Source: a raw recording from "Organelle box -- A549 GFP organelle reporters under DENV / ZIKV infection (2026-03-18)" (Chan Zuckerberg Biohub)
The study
Live A549 human lung adenocarcinoma cells, each well carrying one GFP-tagged organelle marker, were imaged in 3D every 6 hours on a spinning-disk confocal, in two uninfected wells, one dengue-virus well and one Zika-virus well per marker.

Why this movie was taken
It is one of 9 fields from dengue-infected well C4 with this marker, part of a collection made to compare organelles across conditions. Nobody chose it for what it shows, and it may be uneventful. Left panel: GFP-tagged ATG101, a marker for autophagosome formation sites, as a maximum projection that may not span the cells' whole depth (gamma 0.7, fixed contrast; the brightest parts can saturate). Right panel: label-free phase of the same field, one plane, reconstructed from brightfield. There are only 4 frames, at 0, 6, 12 and 18 h after the first; filming began a few hours after virus was added, and the dose is not given. Scale 0.353 µm per pixel. No channel reports which cells are infected. Cells can move, divide or detach unseen between frames. Bleaching, drift and focus are not corrected. Fields of one well may overlap and are not independent replicates.

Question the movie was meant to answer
In a dengue-infected well, do the ATG101-GFP signal, its distribution in the cells, or the cells' shape and number change over 18 h, and if so how?

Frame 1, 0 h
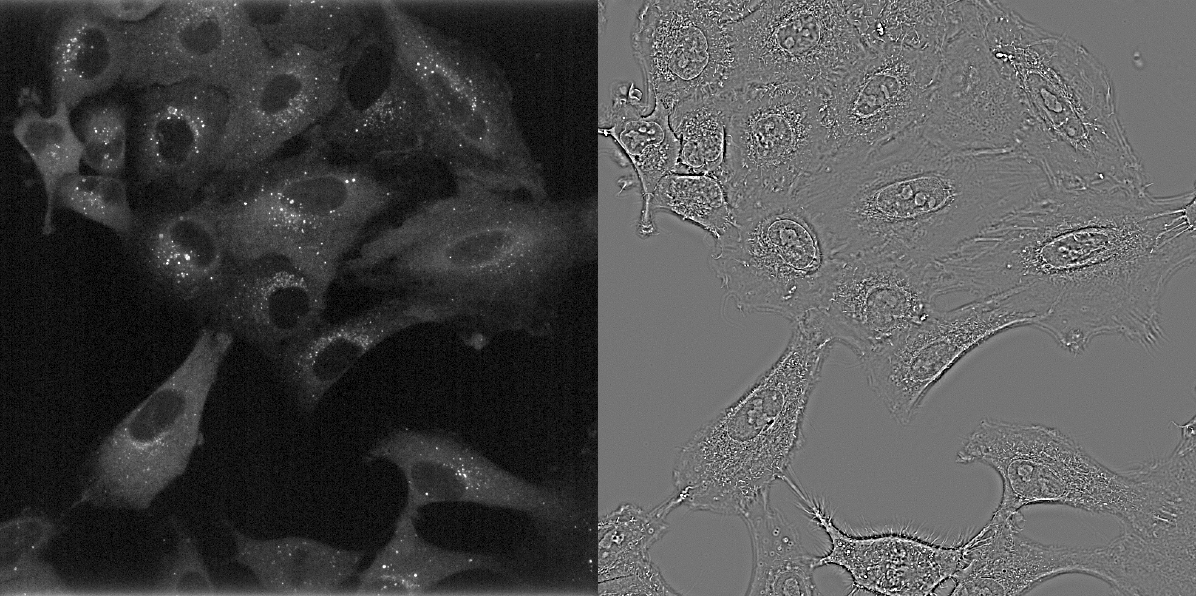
ATG101 belongs to the ULK1 complex, with ULK1, ATG13 and FIP200, and helps stabilise ATG13. In fed cells much of this complex is known to stay dispersed in the cytosol; when autophagy is induced it gathers at ER-associated sites, where it starts building the membrane that becomes an autophagosome. Dengue remodels ER membranes around the nucleus for replication, and other work shows it both exploits and disrupts autophagy. The experiment therefore asks whether infection redistributes this initiation machinery or alters the cells themselves.

At this early stage the A549 cells look largely healthy: most are flat and firmly spread, with intact nuclei and clear nucleoli, forming a loose sheet bordered by open substrate. A few smaller, compact cells sit at one edge of the sheet. ATG101-GFP fills the cytoplasm and is weaker in most nuclei, as expected for a protein held mostly in a large cytosolic complex, while puncta cluster beside the nucleus. Cells differ: one holds large, bright puncta and neighbours carry a cap of fine ones. The elongated cell below them has a bright diffuse pool but also a crescent of fine puncta along one side of its nucleus. The fine puncta are probably initiation sites; the largest could instead be aggregates or lysosomal material. Such variation may reflect expression level or basal autophagy, so it cannot identify infected cells.

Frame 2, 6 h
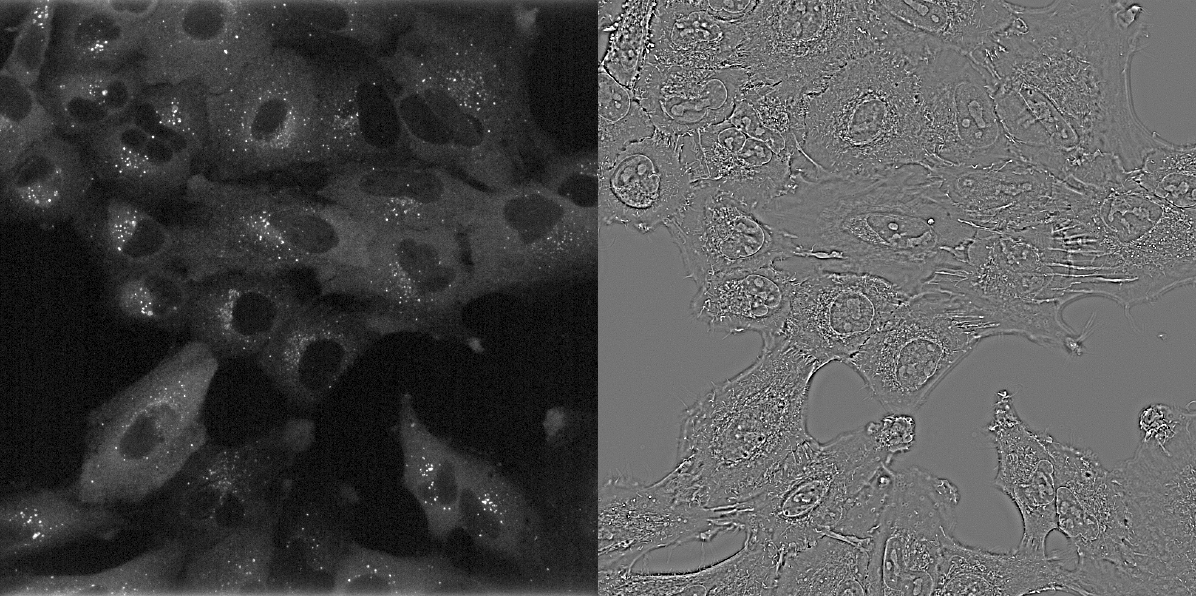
The initiation machinery keeps its basic layout over these 6 h: ATG101-GFP still fills the cytoplasm, is weaker in nuclei, and forms puncta beside them. The elongated cell at the gap has rearranged its sites: the crescent on one side of its nucleus has become a wider scatter of fine puncta, its brighter spots rising from about 20 to about 30, while its body has broadened. The modest rise may reflect more initiation, through basal turnover, spreading-related stress or infection, but one snapshot of short-lived sites cannot show a sustained increase. Its neighbours keep their perinuclear clusters, so there is no common shift across the sheet.

The cells are moving, and the field is more crowded, with cell cover rising from roughly 55% to 67%. Where one cell held large bright puncta, two smaller cells now each carry a cluster, which suggests division sharing them out, though a neighbour could have moved in. One cell in the upper sheet has a lobed or multiple nucleus, possibly after faulty mitosis. Two small, rounded, granular bodies with weak GFP may be dying cells, but most cells remain well spread, so widespread virus-induced damage is not evident.

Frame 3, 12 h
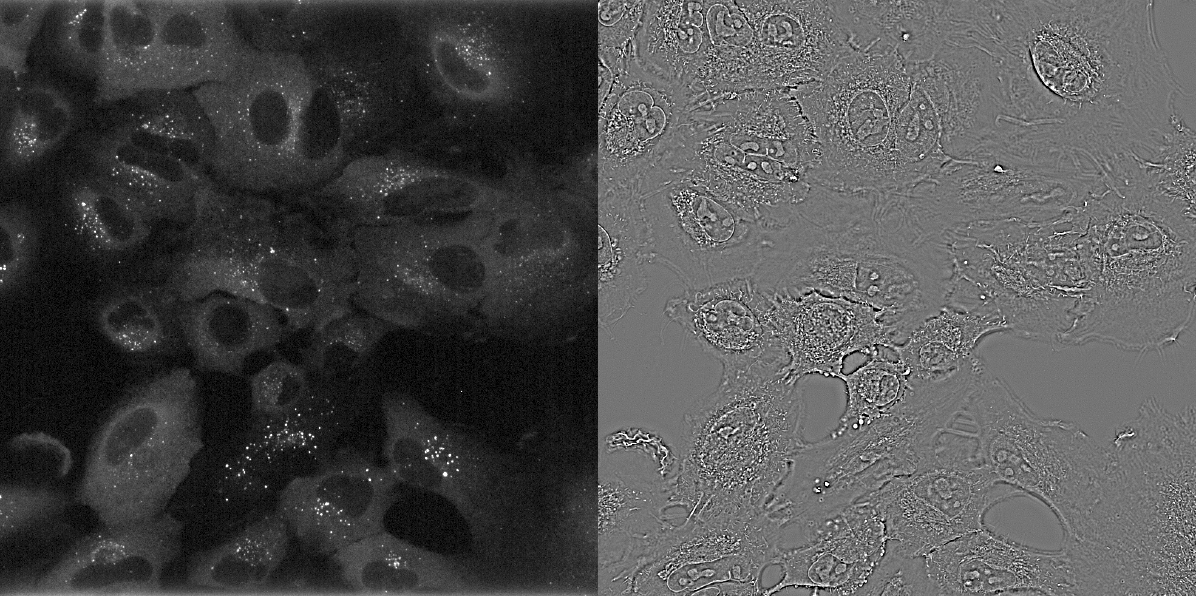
Cells are redistributing their ATG101 individually, with no shift shared across the sheet. The elongated bright cell now has about 10 of the brighter puncta, against about 30 at 6 h, and a mostly diffuse pool. Such sites are short-lived, with ATG13 staying for only about 3 min in other work [PMC7138195], so the fall does not show whether an episode of initiation ended or the count simply fluctuates. A central cell above it has likewise lost most of its perinuclear cap while drawing in and developing a sharply outlined margin. Its nucleus still excludes ATG101-GFP, so the envelope is probably intact. It could be approaching division, whose onset is known to suppress initiation [PMC7138195], but contraction for other reasons is equally possible.

The opposite appears in a thin, dim cell near the gap, which now holds many large puncta while its cytosolic signal is barely above bare substrate. It may be the dim cell with fine puncta seen there at 6 h, having concentrated its ATG101 into foci or lysosome-delivered material; a newcomer is also possible.

Two small cells lie where one larger cell sat, perhaps daughters of a division. The cell with the lobed or multiple nucleus apparently persists, with puncta on both sides of its nuclei. A granular, crescent-shaped body on open substrate may be a dying cell, but most cells remain spread, without general cytopathic damage.

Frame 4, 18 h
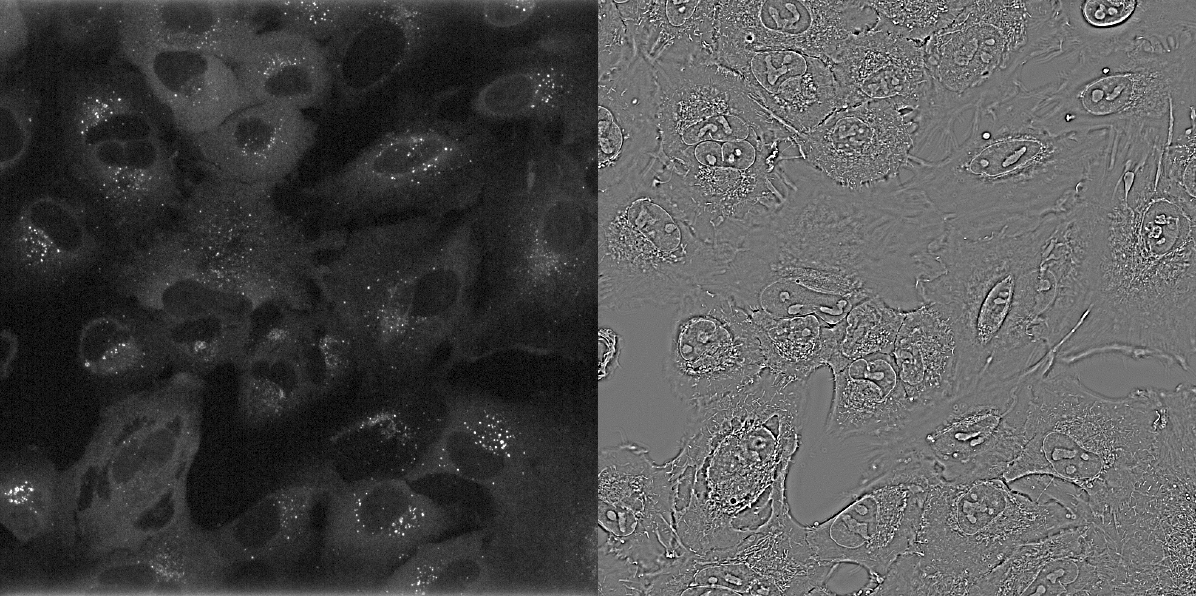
ATG101 is still being rearranged cell by cell, with no redistribution shared across the sheet by 18 h. The thin, dim cell near the gap, if it is the same one, now has a fine, partly linear cluster along the nuclear edge instead of scattered large puncta, which would argue against a terminal aggregate. Two neighbours keep large bright puncta. As initiation sites last only minutes in other work, these are either continually renewed or longer-lived material such as aggregates or lysosomal contents.

The elongated bright cell has spread by roughly 40% since 12 h, to about 2,000 µm², and its diffuse ATG101-GFP has dimmed by about 30%, probably in large part because the same pool lies in a wider, thinner cell. Several angular areas around its nucleus, the largest about 15 by 8 µm, hold only about a third of the cytoplasmic signal. They have sharp phase borders and smooth interiors lacking granular organelles. Openings or very thin patches left as the margin stretched away from the compact organelle-filled centre fit this well; large vacuoles or swollen ER remain possible, and nothing here links them to infection.

Below the large central cell, four compact cells now lie where three were seen at 12 h, some with a tight perinuclear cluster of puncta. The central cell that had drawn in may have divided, though arrival of a neighbour is not excluded. The cell with the lobed nucleus now clearly shows at least two nuclear bodies, one of them notched, with puncta on both sides. The crescent-shaped body is no longer in its place; a similar granular body at the field edge, about 35 µm away, may be the same one displaced. Most cells remain spread with clear nucleoli, so widespread cytopathic damage is still not evident.

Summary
ATG101 stabilises ATG13 within the ULK1 complex, which is known to gather at ER-associated sites when autophagosome formation begins. Throughout the movie, A549 cells keep most ATG101-GFP in the cytoplasm, with less in most nuclei, and puncta mainly beside the nucleus. Individual cells change this balance at different times. The elongated bright cell has a perinuclear crescent of fine puncta at 0 h, more scattered ones at 6 h and few by 12 h (about 20, 30 and 10 brighter spots). By 18 h it has spread widely, its diffuse signal has dimmed, and several areas around its nucleus contain little ATG101. A thin, dim cell near the gap holds large scattered puncta at 12 h; what is probably the same cell has a finer cluster along its nucleus at 18 h. Meanwhile cells migrate and spread into open substrate and probably divide; cell cover rises from roughly 55% to 71% of the field. A few rounded or crescent-shaped granular bodies may be dying cells, but most cells remain spread.

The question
The movie answers partly. Puncta change within individual cells, but no redistribution is shared across the sheet: puncta hold a nearly constant 8–9% of the cell-area signal. Median ATG101-GFP in cell areas falls by about a quarter over 18 h. Three uninfected fields also fall, by about 11–16%, and two other fields of the dengue well by 0–18%, so bleaching and thinner spreading are enough to explain a decline and dengue need not be invoked. The punctate share rises slightly in the three dengue-well fields and is flat or slightly lower in the uninfected ones; with one infected well and possibly overlapping fields, this cannot be called an effect. Cells change shape as they spread, and about 30 nuclei are visible at 18 h against about 20 at 0 h, though migration and division cannot be separated; uninfected fields fill in too. Widespread cytopathic damage is not evident by 18 h. Dengue's effect on single cells cannot be judged because infected cells are unidentified.

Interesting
1. The elongated cell develops perinuclear areas poor in ATG101 by 18 h, up to about 15 µm long, angular and sharply bordered, as its body spreads and dims. Openings or thinned patches from stretching seem more likely than vacuoles or swollen ER, and their size argues against lipid droplets. A stretched cell in another field of the dengue well shows similar areas at 18 h; none as large was noticed in the uninfected fields viewed, but two cases cannot link them to infection. Their presence is fairly certain, their identity unknown. A membrane dye with full-depth imaging, plus ER and LAMP1 markers and dengue NS3 or dsRNA staining, would distinguish these.

2. Puncta do not simply follow cytosolic ATG101 level: the bright elongated cell has few at 12 h, while the dim cell beside the gap has many with almost no cytosolic signal. Recruitment may depend on each cell's autophagy state, or the large foci may be aggregates or lysosomal material. ATG13 leaves normal sites after about 3 min [PMC7138195], so frames 6 h apart cannot follow one. The contrast is clear, its cause uncertain. Minute-scale imaging with FIP200, LC3 and LAMP1, with and without a ULK1 inhibitor, would test this.

3. A cell with a lobed or multiple nucleus apparently persists from 6 to 18 h, with puncta on both sides of its nuclei at 12 and 18 h. Failed division may have left two organelle centres, or two cells may be pressed together. Multinucleate cells also occur in uninfected wells, so this need not reflect dengue. Confidence is moderate for persistence, low for cause; nuclear, membrane and centrosome markers with frequent imaging would test it.

